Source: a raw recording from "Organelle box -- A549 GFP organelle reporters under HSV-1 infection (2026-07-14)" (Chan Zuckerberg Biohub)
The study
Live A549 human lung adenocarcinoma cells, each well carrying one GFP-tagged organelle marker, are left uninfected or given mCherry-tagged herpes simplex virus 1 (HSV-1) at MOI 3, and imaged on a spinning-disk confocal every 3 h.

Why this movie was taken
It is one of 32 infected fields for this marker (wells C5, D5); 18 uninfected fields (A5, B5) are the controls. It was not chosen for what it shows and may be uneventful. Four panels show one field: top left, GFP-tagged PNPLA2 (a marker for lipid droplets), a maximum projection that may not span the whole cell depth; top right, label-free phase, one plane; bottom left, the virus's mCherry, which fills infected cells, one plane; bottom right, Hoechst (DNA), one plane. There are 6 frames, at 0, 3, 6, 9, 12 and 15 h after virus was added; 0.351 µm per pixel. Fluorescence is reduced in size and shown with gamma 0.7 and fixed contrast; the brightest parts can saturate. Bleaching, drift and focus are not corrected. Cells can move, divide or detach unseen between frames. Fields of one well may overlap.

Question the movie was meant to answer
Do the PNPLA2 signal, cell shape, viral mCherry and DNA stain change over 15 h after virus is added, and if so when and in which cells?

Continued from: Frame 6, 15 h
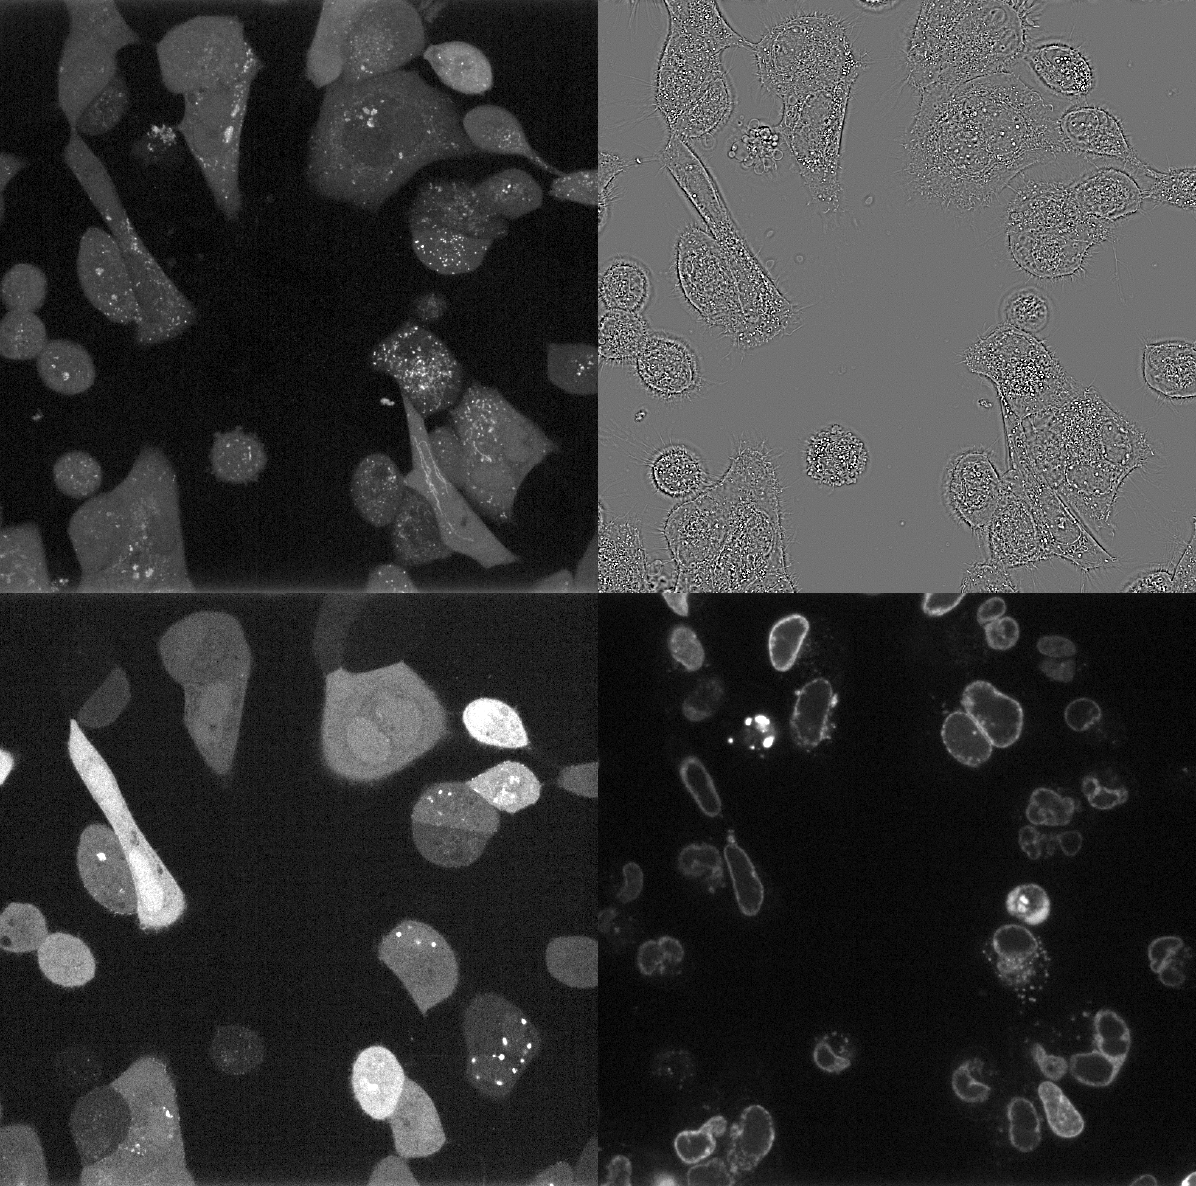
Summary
PNPLA2, the lipase that opens lipid-droplet breakdown, marks puncta, probably droplets, and a diffuse cytoplasmic pool. HSV-1 expresses its genes in the nucleus, where, from other work, growing replication compartments displace host chromatin (PMC6832731).

At 0 h the cells form a loose sheet, and one cell in metaphase has apparently divided by 3 h. No cell shows viral mCherry at either time. Weak reporter appears in a few cells at 6 h, in about a dozen by 9 h and in most by 15 h, rising at different rates in neighbouring cells. Hoechst rims around dim nuclear interiors appear by 6 h and become widespread at 12–15 h, consistent with replication compartments. From 12 h mCherry is enriched over such nuclei in the large spread and elongated cells. Each of these apparently arose by fusion of two cells between 6 and 9 h.

Cells retract, round or part from neighbours, most strongly from 3 to 12 h, though some respread. PNPLA2 puncta persist but rearrange differently from cell to cell. One mCherry-negative cell, probably a daughter of the 0 h mitosis, condenses by 12 h and has separate DNA globules by 15 h.

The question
Viral mCherry clearly rises: absent at 0 and 3 h, weak at 6 h, brighter and in more cells at 9, 12 and 15 h; two uninfected fields stayed at background. Hoechst changes from filled to rimmed nuclei from 6 h, most clearly at 12–15 h, mainly in positive cells but also in some with little reporter; such hollow nuclei were rare in those uninfected fields. Cell shape changes too: cells cover about 64% of the field at 0 h and 37% at 15 h, with similar falls in two other infected fields, while three uninfected fields gained cover. Retraction is therefore tied to infection, but it begins before many cells are visibly positive and does not map onto reporter in single cells. PNPLA2 puncta cluster, loosen or form lines without a common direction. Its diffuse signal dims by about a sixth, no more than in uninfected fields, and the density of puncta also falls about as much there, so neither fall can be assigned to virus.

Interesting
1. Chromatin remodels before the reporter is obvious: the lower-right cell's nuclei are filled at 9 h and hollow at 12 h with barely detectable mCherry, then it gains bright puncta by 15 h. Replication may outpace reporter build-up. Moderately sure; test with ICP8 staining, viral DNA labelling and a polymerase inhibitor.

2. Some infected cells apparently fuse: between 6 and 9 h the large spread cell loses its border with a small neighbour and gains a second nucleus, and the elongated body also spans two nuclei with nearly equal mCherry. Another infected field holds a similar multinucleate mass. HSV-1 glycoproteins can fuse cells (PMC8472851). Moderately sure, since overlap between 3 h frames could mislead; test with a membrane label, mixed-colour cells and faster imaging.

3. mCherry takes two forms: the elongated cell brightens diffusely, while the oval cell changes from many fine puncta at 9 h to a few large ones by 12 h; fine puncta are already present in one spread cell at 6 h. Puncta could be viral assemblies, aggregates or lysosomal reporter. The difference is clear, its cause unknown; test with LAMP1 and capsid staining.

4. A narrow mCherry-negative cell, largely diffuse for PNPLA2 at 9 h, carries long PNPLA2 lines at 15 h. They might be droplets aligned on cytoskeleton, enzyme on elongated membranes, or a fold in the cell. Streaks also form in the large infected cell, and in strongly mCherry-positive cells of another field, so lines do not mark uninfected cells. Low confidence; test with a neutral-lipid dye, tubulin and actin labels and z-stacks.

